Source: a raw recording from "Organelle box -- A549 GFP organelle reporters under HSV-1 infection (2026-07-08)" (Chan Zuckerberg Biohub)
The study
Live A549 human lung adenocarcinoma cells, each well carrying one GFP-tagged organelle marker, are left uninfected or infected with mCherry-tagged herpes simplex virus 1 (HSV-1) at MOI 3 and imaged on a spinning-disk confocal.

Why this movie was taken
It is one of 32 infected fields (wells B4, C4) filmed with the peroxisome marker PEX3, alongside 18 uninfected fields (wells A4, D4), so that organelle, cell shape, virus signal and nuclei can be compared over time. It was not chosen for what it shows and may be uneventful. Top left: GFP-PEX3, maximum projection that may not span the whole cell depth. Top right: label-free phase, one plane. Bottom left: viral mCherry, which fills infected cells, one plane. Bottom right: Hoechst (DNA), one plane. Seven frames, at 0, 3, 6, 9, 12, 15 and 18 h after virus addition; 0.351 µm per pixel. Fluorescence is reduced in size and shown at gamma 0.7 with fixed contrast; the brightest parts can saturate. Bleaching, drift and focus are uncorrected. Cells can move, divide or detach unseen between frames, and fields of one well may overlap.

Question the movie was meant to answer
Do the peroxisome signal, cell shape, viral mCherry and nuclear DNA stain change over 18 h after virus addition, and if so, when and in which cells?

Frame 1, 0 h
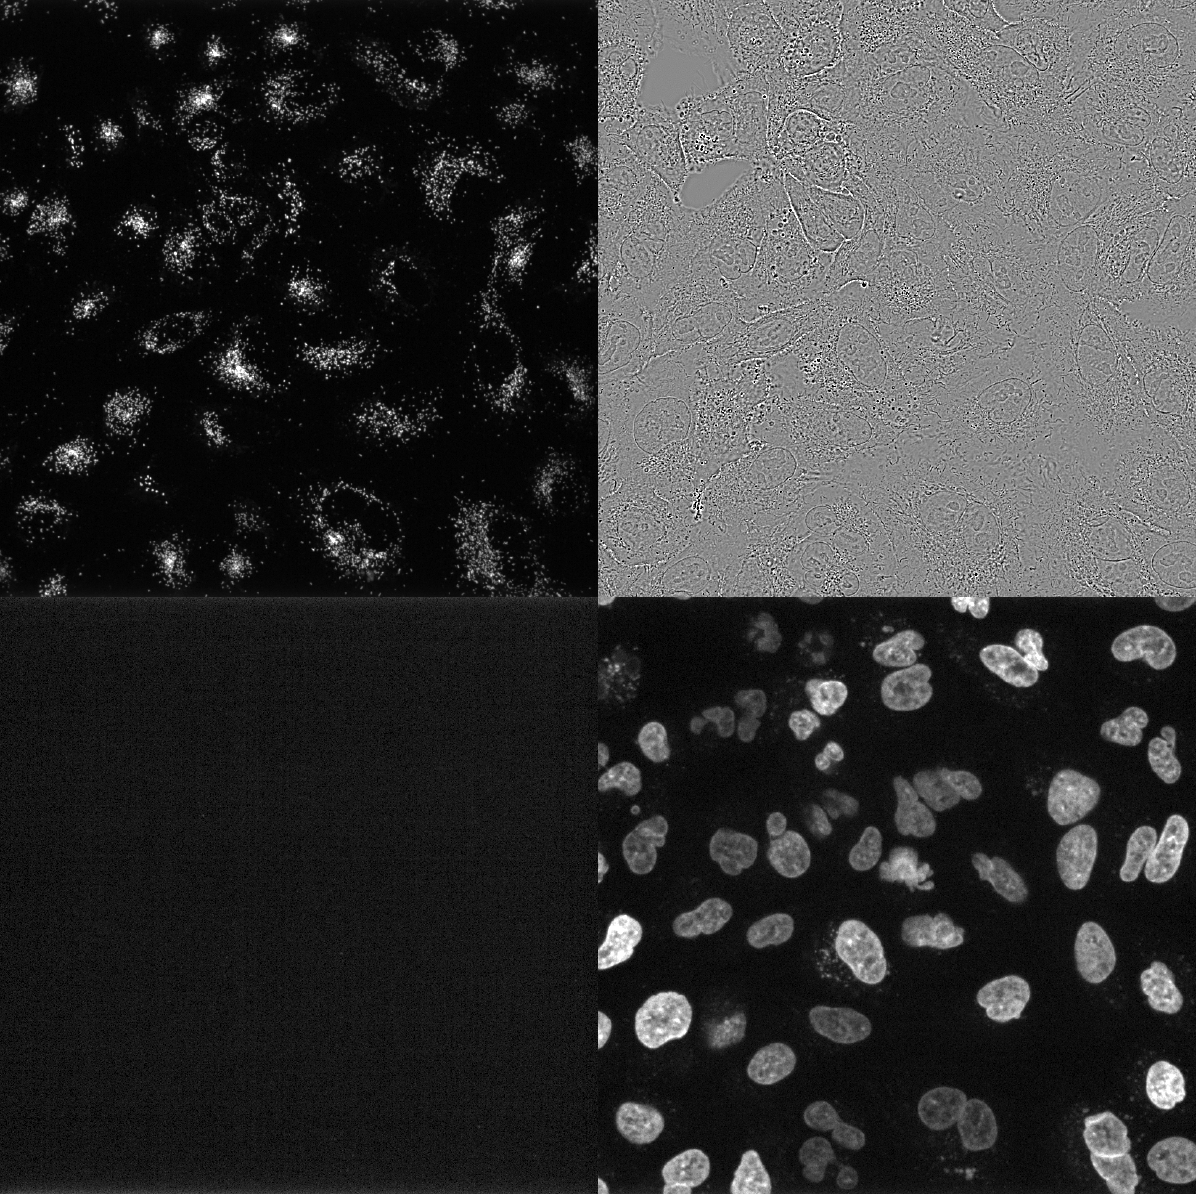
These are A549 cells, a lung adenocarcinoma line, growing as a nearly confluent sheet with a couple of cell-free gaps. GFP-PEX3 sits in the peroxisome membrane, where PEX3 anchors PEX19 to bring in other membrane proteins. Peroxisomes oxidise very-long-chain fatty acids, help make plasmalogens, handle hydrogen peroxide and carry some MAVS, an antiviral signalling adaptor. They move mainly along microtubules and multiply by growth and division. HSV-1 delivers its DNA to the nucleus, where it is transcribed and copied. In other work, its replication compartments push host chromatin to the nuclear edge, and herpesviruses increase peroxisome number, probably to supply envelope lipids. The experiment asks whether peroxisomes, cell shape and chromatin change as viral mCherry appears.

At 0 h the cells show no sign of viral expression: mCherry is at background, as expected before incoming genomes have been expressed. Peroxisomes are separate puncta, packed beside the nucleus in many cells, probably near the centrosome, and spread around it in others, so the starting arrangement already varies. Cells are flat and textured. Most nuclei have mottled chromatin, but many are lobed, paired or accompanied by small fragments, and Hoechst intensity differs widely. These irregularities precede viral expression and cannot later be credited to infection alone.

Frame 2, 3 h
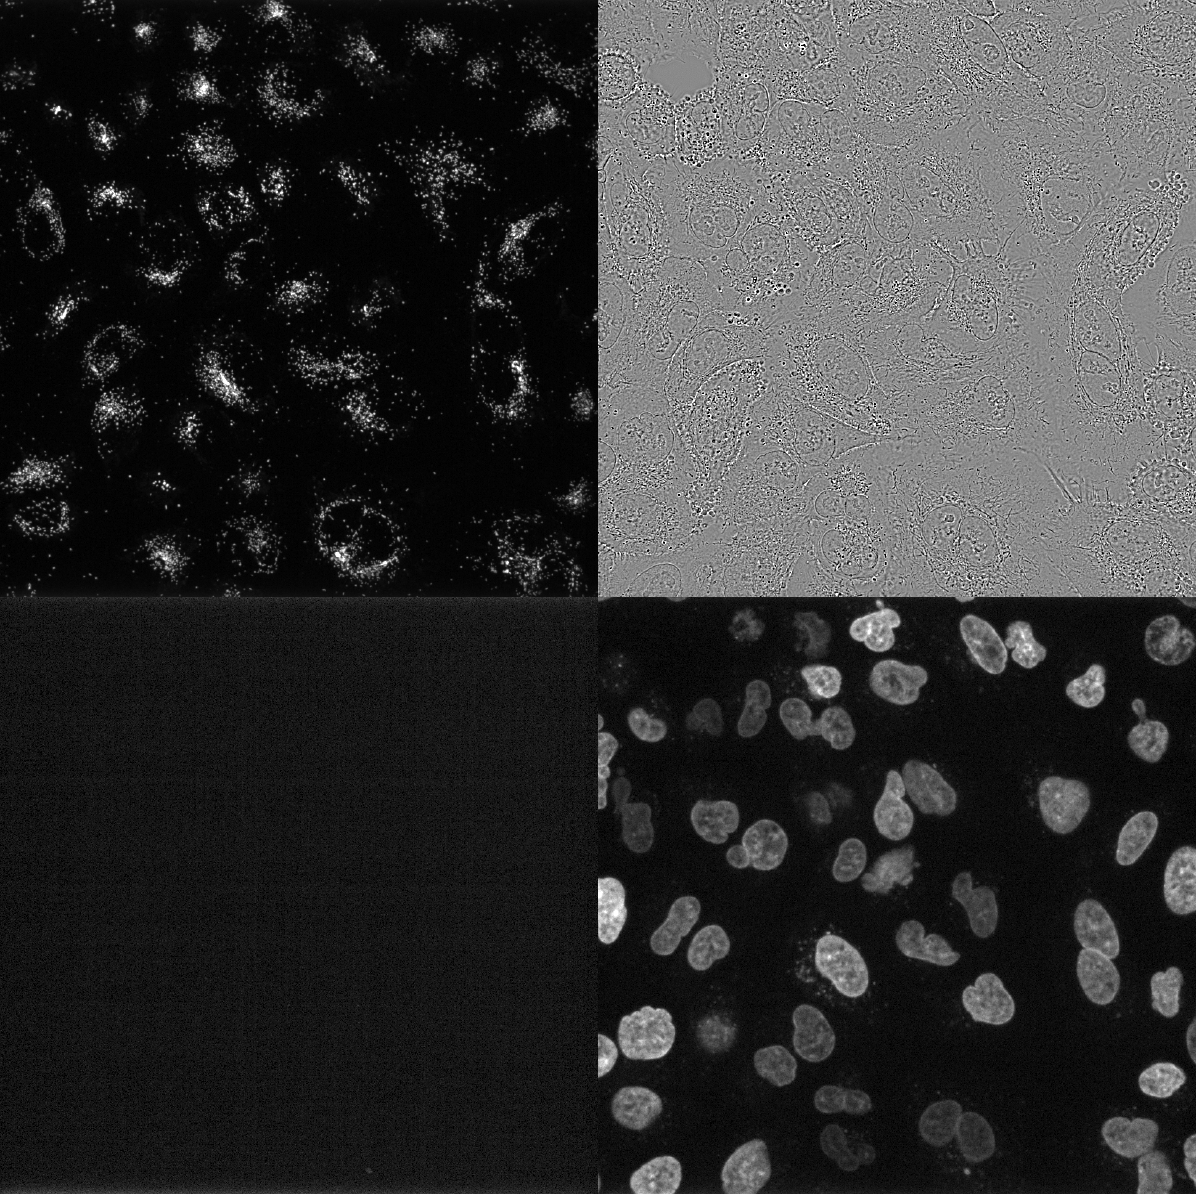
The cells are still in the phase before detectable viral reporter expression: mCherry remains at background across the sheet. This does not mean they are uninfected. In other work, HSV-1 capsids reach the nucleus and immediate-early transcription begins within the first few hours, so virus could be present and active without enough mCherry to detect.

Meanwhile the sheet keeps moving. Neighbours have spread over the smaller cell-free gap and narrowed the larger one, and several nuclei have shifted or turned, so actin-driven motility continues. Straight, thin processes at some cell edges are probably retraction fibres left as cells pull back.

Peroxisomes are still separate puncta, rearranged along with their cells, with both compact and perinuclear ring patterns persisting and no sheet-wide increase. Chromatin staining has already faded across the sheet: typical nuclear Hoechst intensity is down by roughly a quarter, a fall also seen in the other infected fields examined but much smaller in two uninfected ones. Bleaching alone therefore explains it poorly, though dye loading or washout could differ between wells. No nucleus yet shows clear chromatin margination.

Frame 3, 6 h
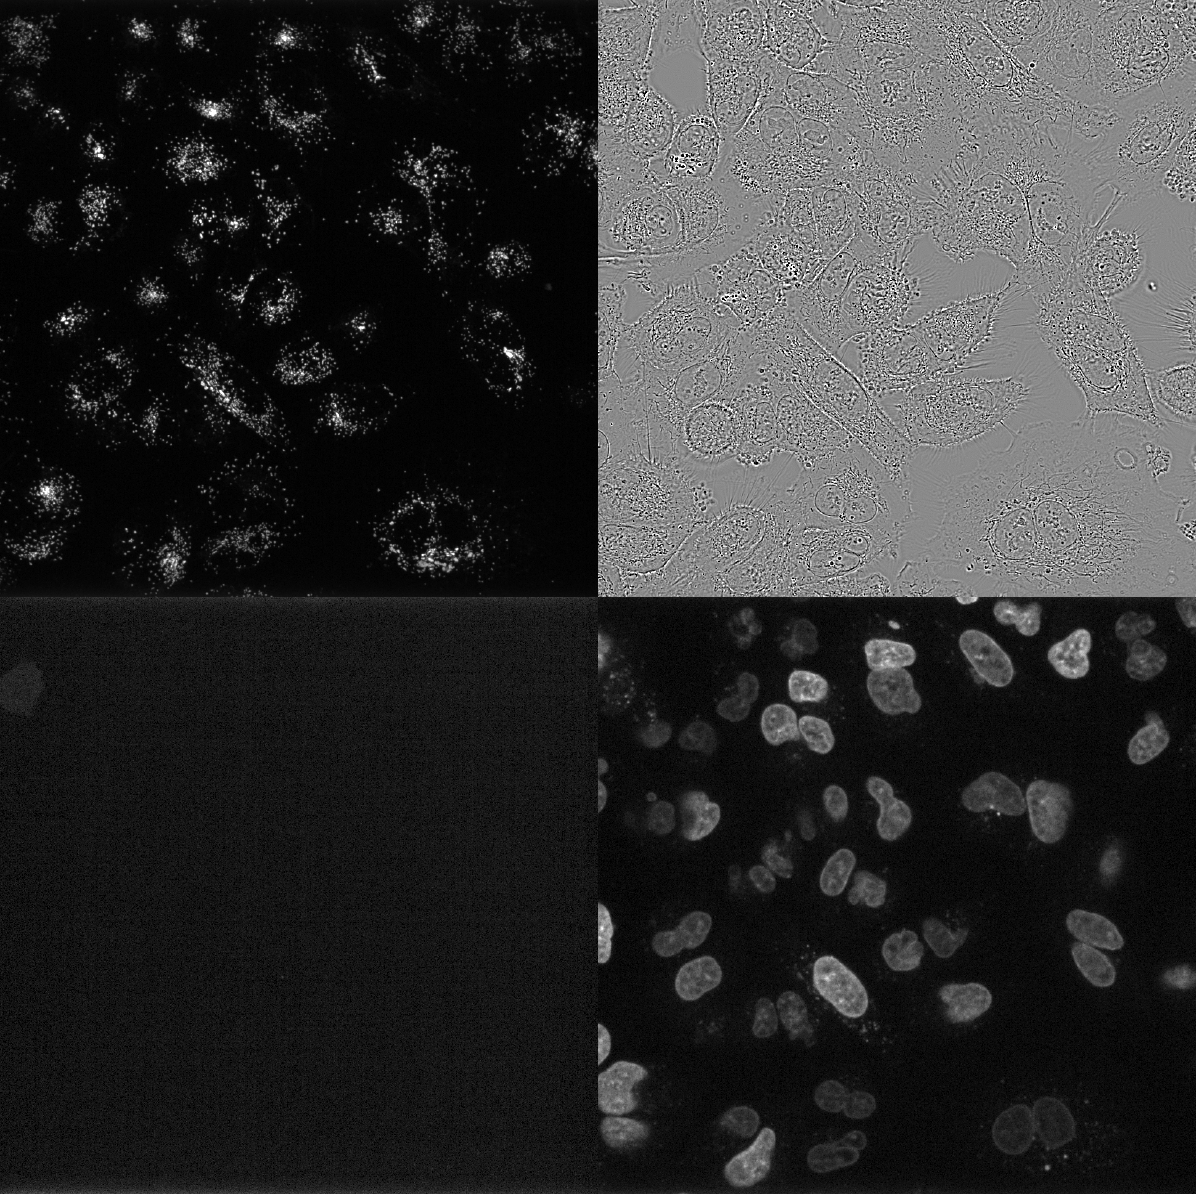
The first cell has now made enough viral mCherry to detect: one cell at the edge of the field, near the remaining gap, is faintly and evenly filled, while the rest stay at background. Its lead over its neighbours could reflect more incoming genomes or faster expression; dark neighbours may still be infected.

The larger change is in adhesion and shape. The spreading seen by 3 h has reversed: many cells have drawn in their thin margins, opening new gaps, and combs of retraction fibres mark where they stayed attached. Some are now angular or spindle-shaped, probably because actomyosin tension is outpacing adhesion. Uninfected fields stay spread over the same interval, one of them still closing its gaps, so infection is the likelier cause even though most of these cells show no reporter yet. The timing varies, because a field from the other infected well is still intact at 6 h.

Peroxisomes remain discrete puncta that follow the new cell outlines, but total GFP-PEX3 has dropped to about 70% of its starting level. The paired nuclei of one large cell look dimmer with a relatively brighter rim, possibly early chromatin displacement, though focus could contribute.

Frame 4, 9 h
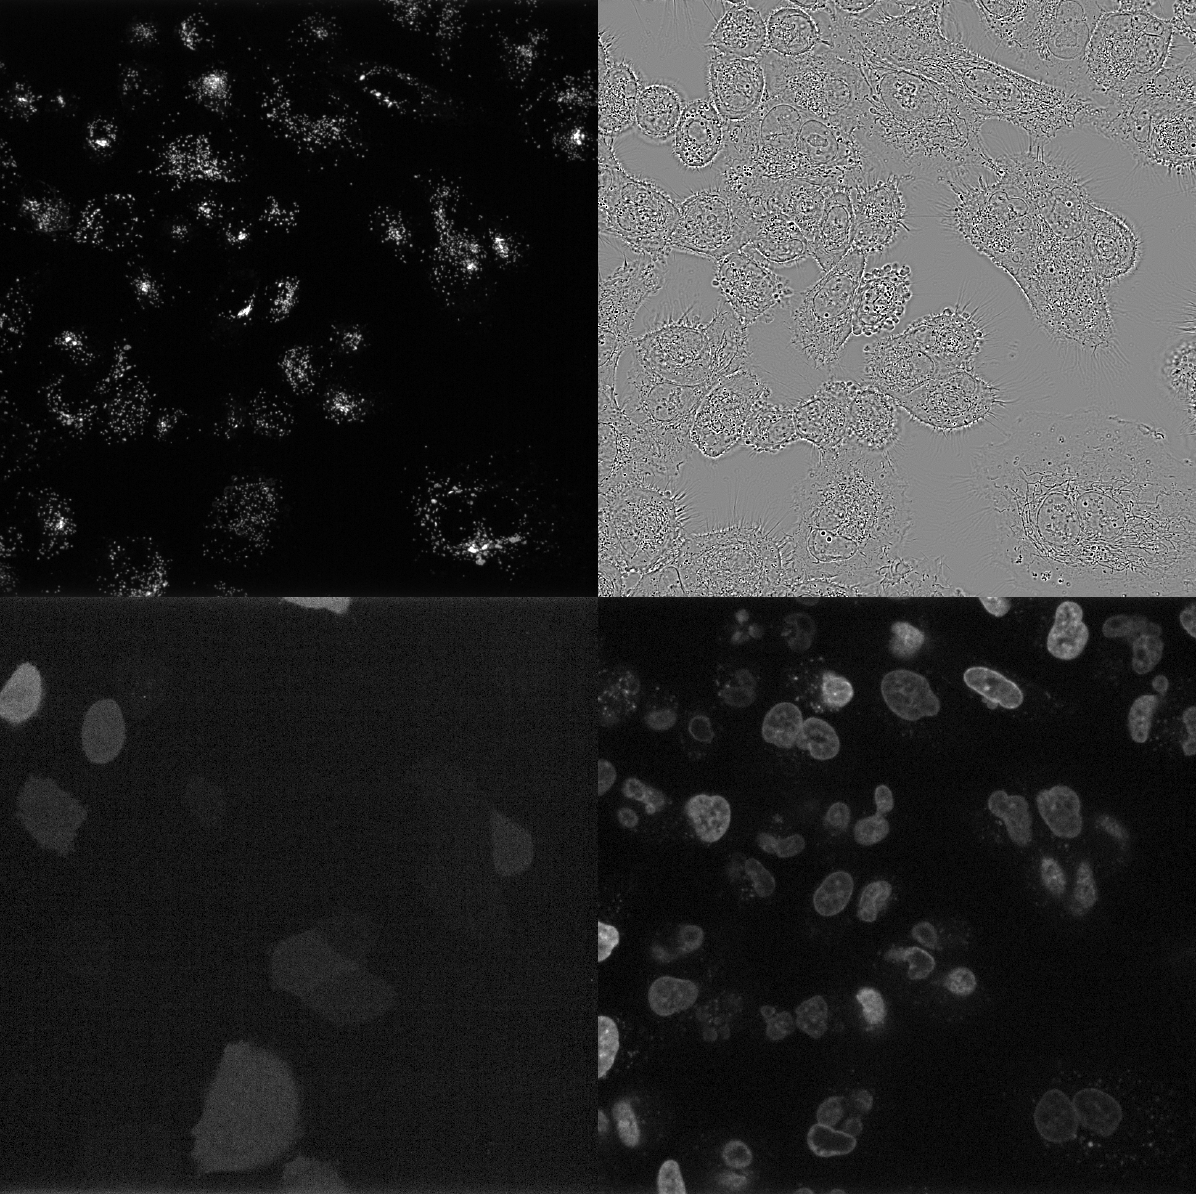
Viral gene expression has now spread to about a dozen clearly positive cells, plus a few barely above background. The first mCherry-positive cell is much brighter and more compact. This unsynchronised onset fits differences in incoming genome number or in how quickly each cell permits expression.

Cells at the right now appear to be fusing. At 6 h two cells met at a sharp border above a binucleate neighbour, each with its own peroxisomes; now one outline holds all four nuclei. Two of these former cells share an even, faint mCherry level without a border, while the third part is still at background.

Chromatin changes in some positive cells: the small rounded cell beside the gap, the large lower cell and one of the central group have hollow nuclei with Hoechst at the rim, consistent with replication compartments displacing host DNA. The link is imperfect, because an elongated mCherry-negative cell has a similar rim and the binucleate giant remains dim-rimmed but negative.

Retraction has continued, splitting the sheet into islands with about a sixth of the area bare. Negative cells round up too, and one is blebbing heavily, probably under stress or dying, so contraction does not track reporter level. Peroxisomes are clumped in the small rounded positive cell but dispersed in the large one; total GFP-PEX3 is down to just over half.

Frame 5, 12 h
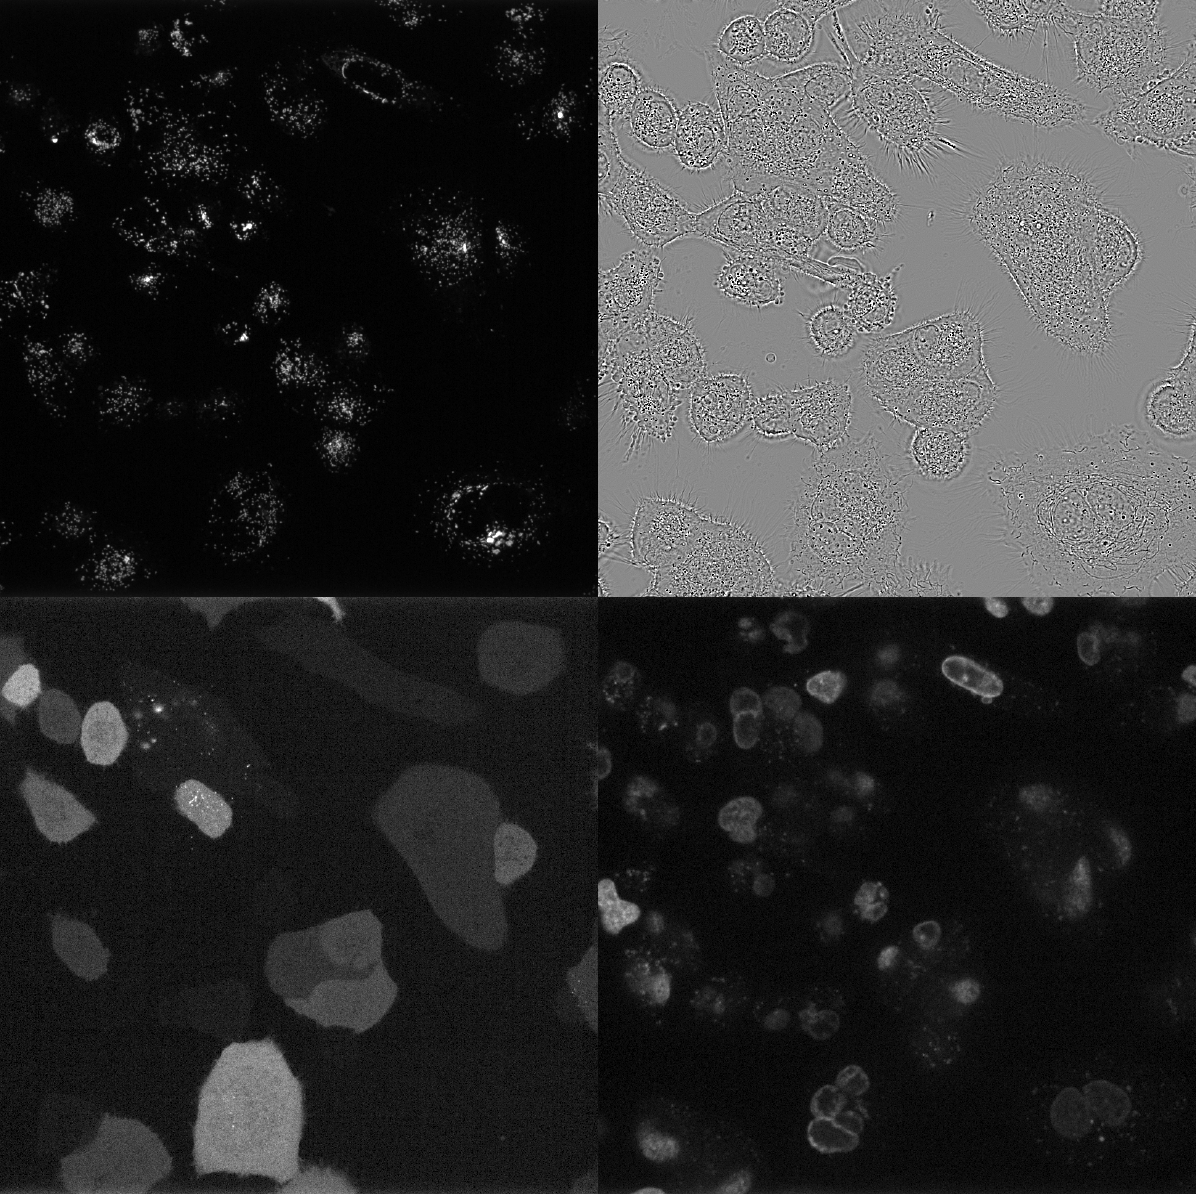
Viral gene expression has spread to about two dozen cells, and many of the earlier positives are much brighter as reporter builds up. Touching cells still differ sharply, as in the central trio, so each runs on its own schedule.

The elongated cell, the exception at 9 h, is now faintly mCherry-positive: its rimmed chromatin came before detectable reporter, so it was probably already infected. Its peroxisomes outline the nucleus closely. In the large lower cell, all the nuclear lobes are now hollow and rimmed, consistent with expanding replication compartments, yet the cell remains spread. Many other nuclei are too blurred to judge.

The right-hand body has completed its apparent fusion: the part still dark at 9 h now has the same mCherry level as the rest, no internal border remains, and the separate peroxisome sets have pooled in one central cluster. Its brighter neighbour stays separate. An upper body holding four nuclei also has one dim, even mCherry level, perhaps a second fusion, with bright mCherry puncta that may be vesicles or aggregates.

The binucleate giant remains negative and a newly rounded cell is at most barely above background, so rounding still does not track reporter. Total GFP-PEX3 has fallen to about 40% of its starting level, with dimmer puncta and fewer countable, whereas uninfected fields show no such loss.

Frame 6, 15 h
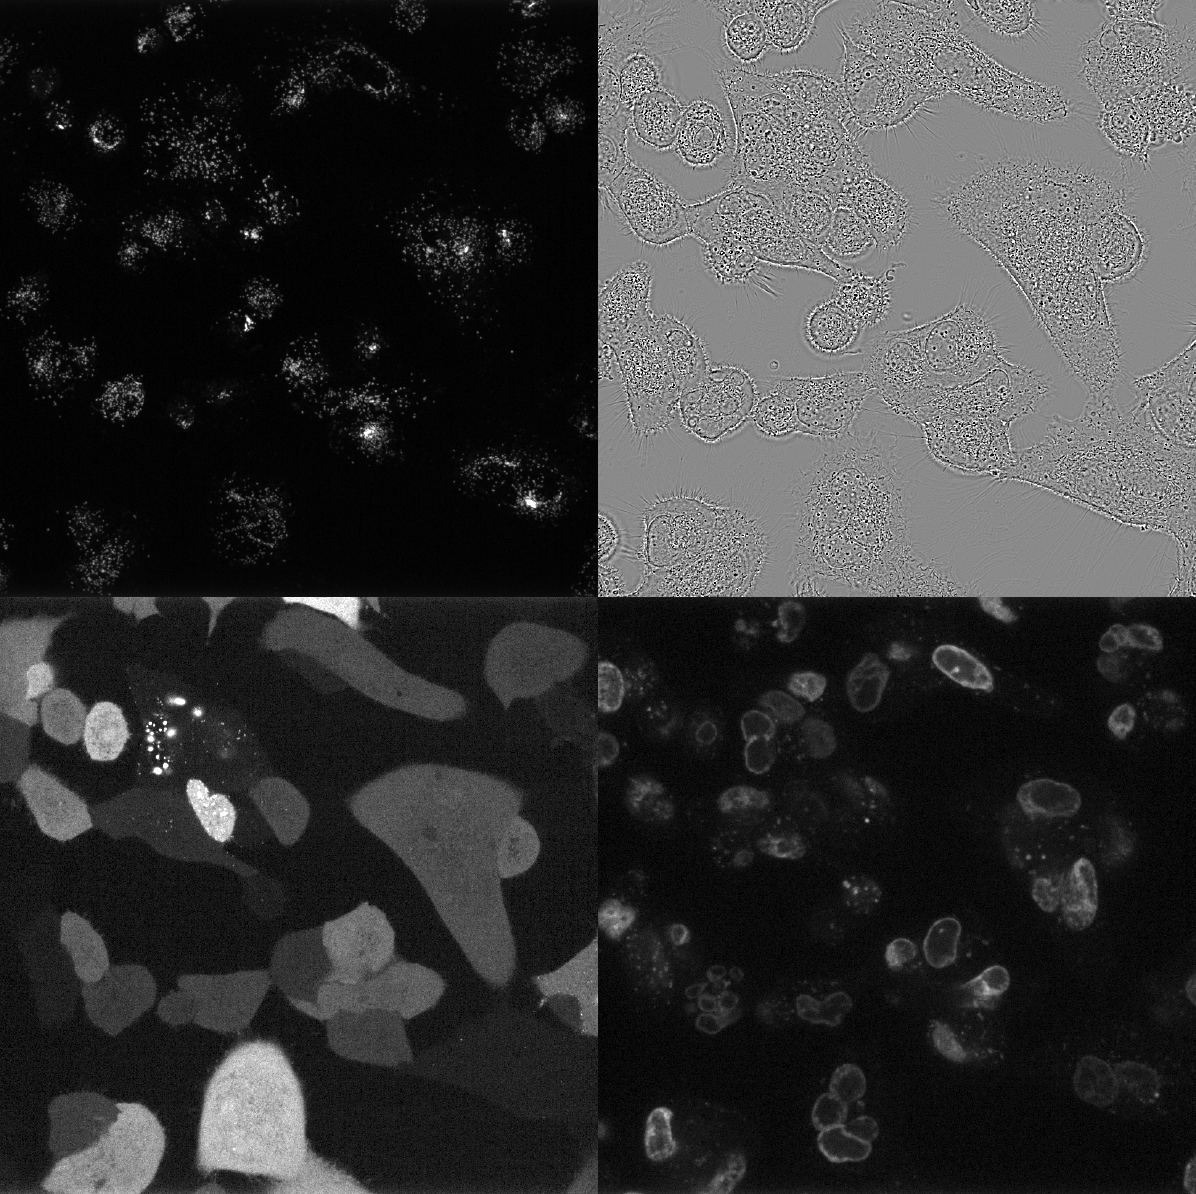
Infection is now expressed in most cells: about thirty-five carry mCherry, including the binucleate giant and the cell newly rounded at 12 h. The giant's dim-rimmed nuclei therefore preceded detectable reporter, as in the elongated cell. The rounded cell has flattened and rejoined the central island, while the giant has spread into contact with it, so infected cells can still re-adhere and earlier retraction was not simply terminal rounding.

Hollow, rimmed nuclei now appear across the field, including the right-hand body and a cell with many small nuclear lobes. This fits expanding replication compartments, though sharper focus reveals some of them. The right-hand body remains evenly filled around several nuclei and is extending a long arm downward, so it still spreads as one unit, while its neighbour keeps a border.

One dim upper body has gained larger, brighter mCherry puncta, probably lysosomes holding protein taken up or degraded by autophagy, or aggregates. Peroxisomes remain punctate; total GFP-PEX3 has stopped falling but stays near 40% of its starting level. The elongated cell's perinuclear ring has loosened.

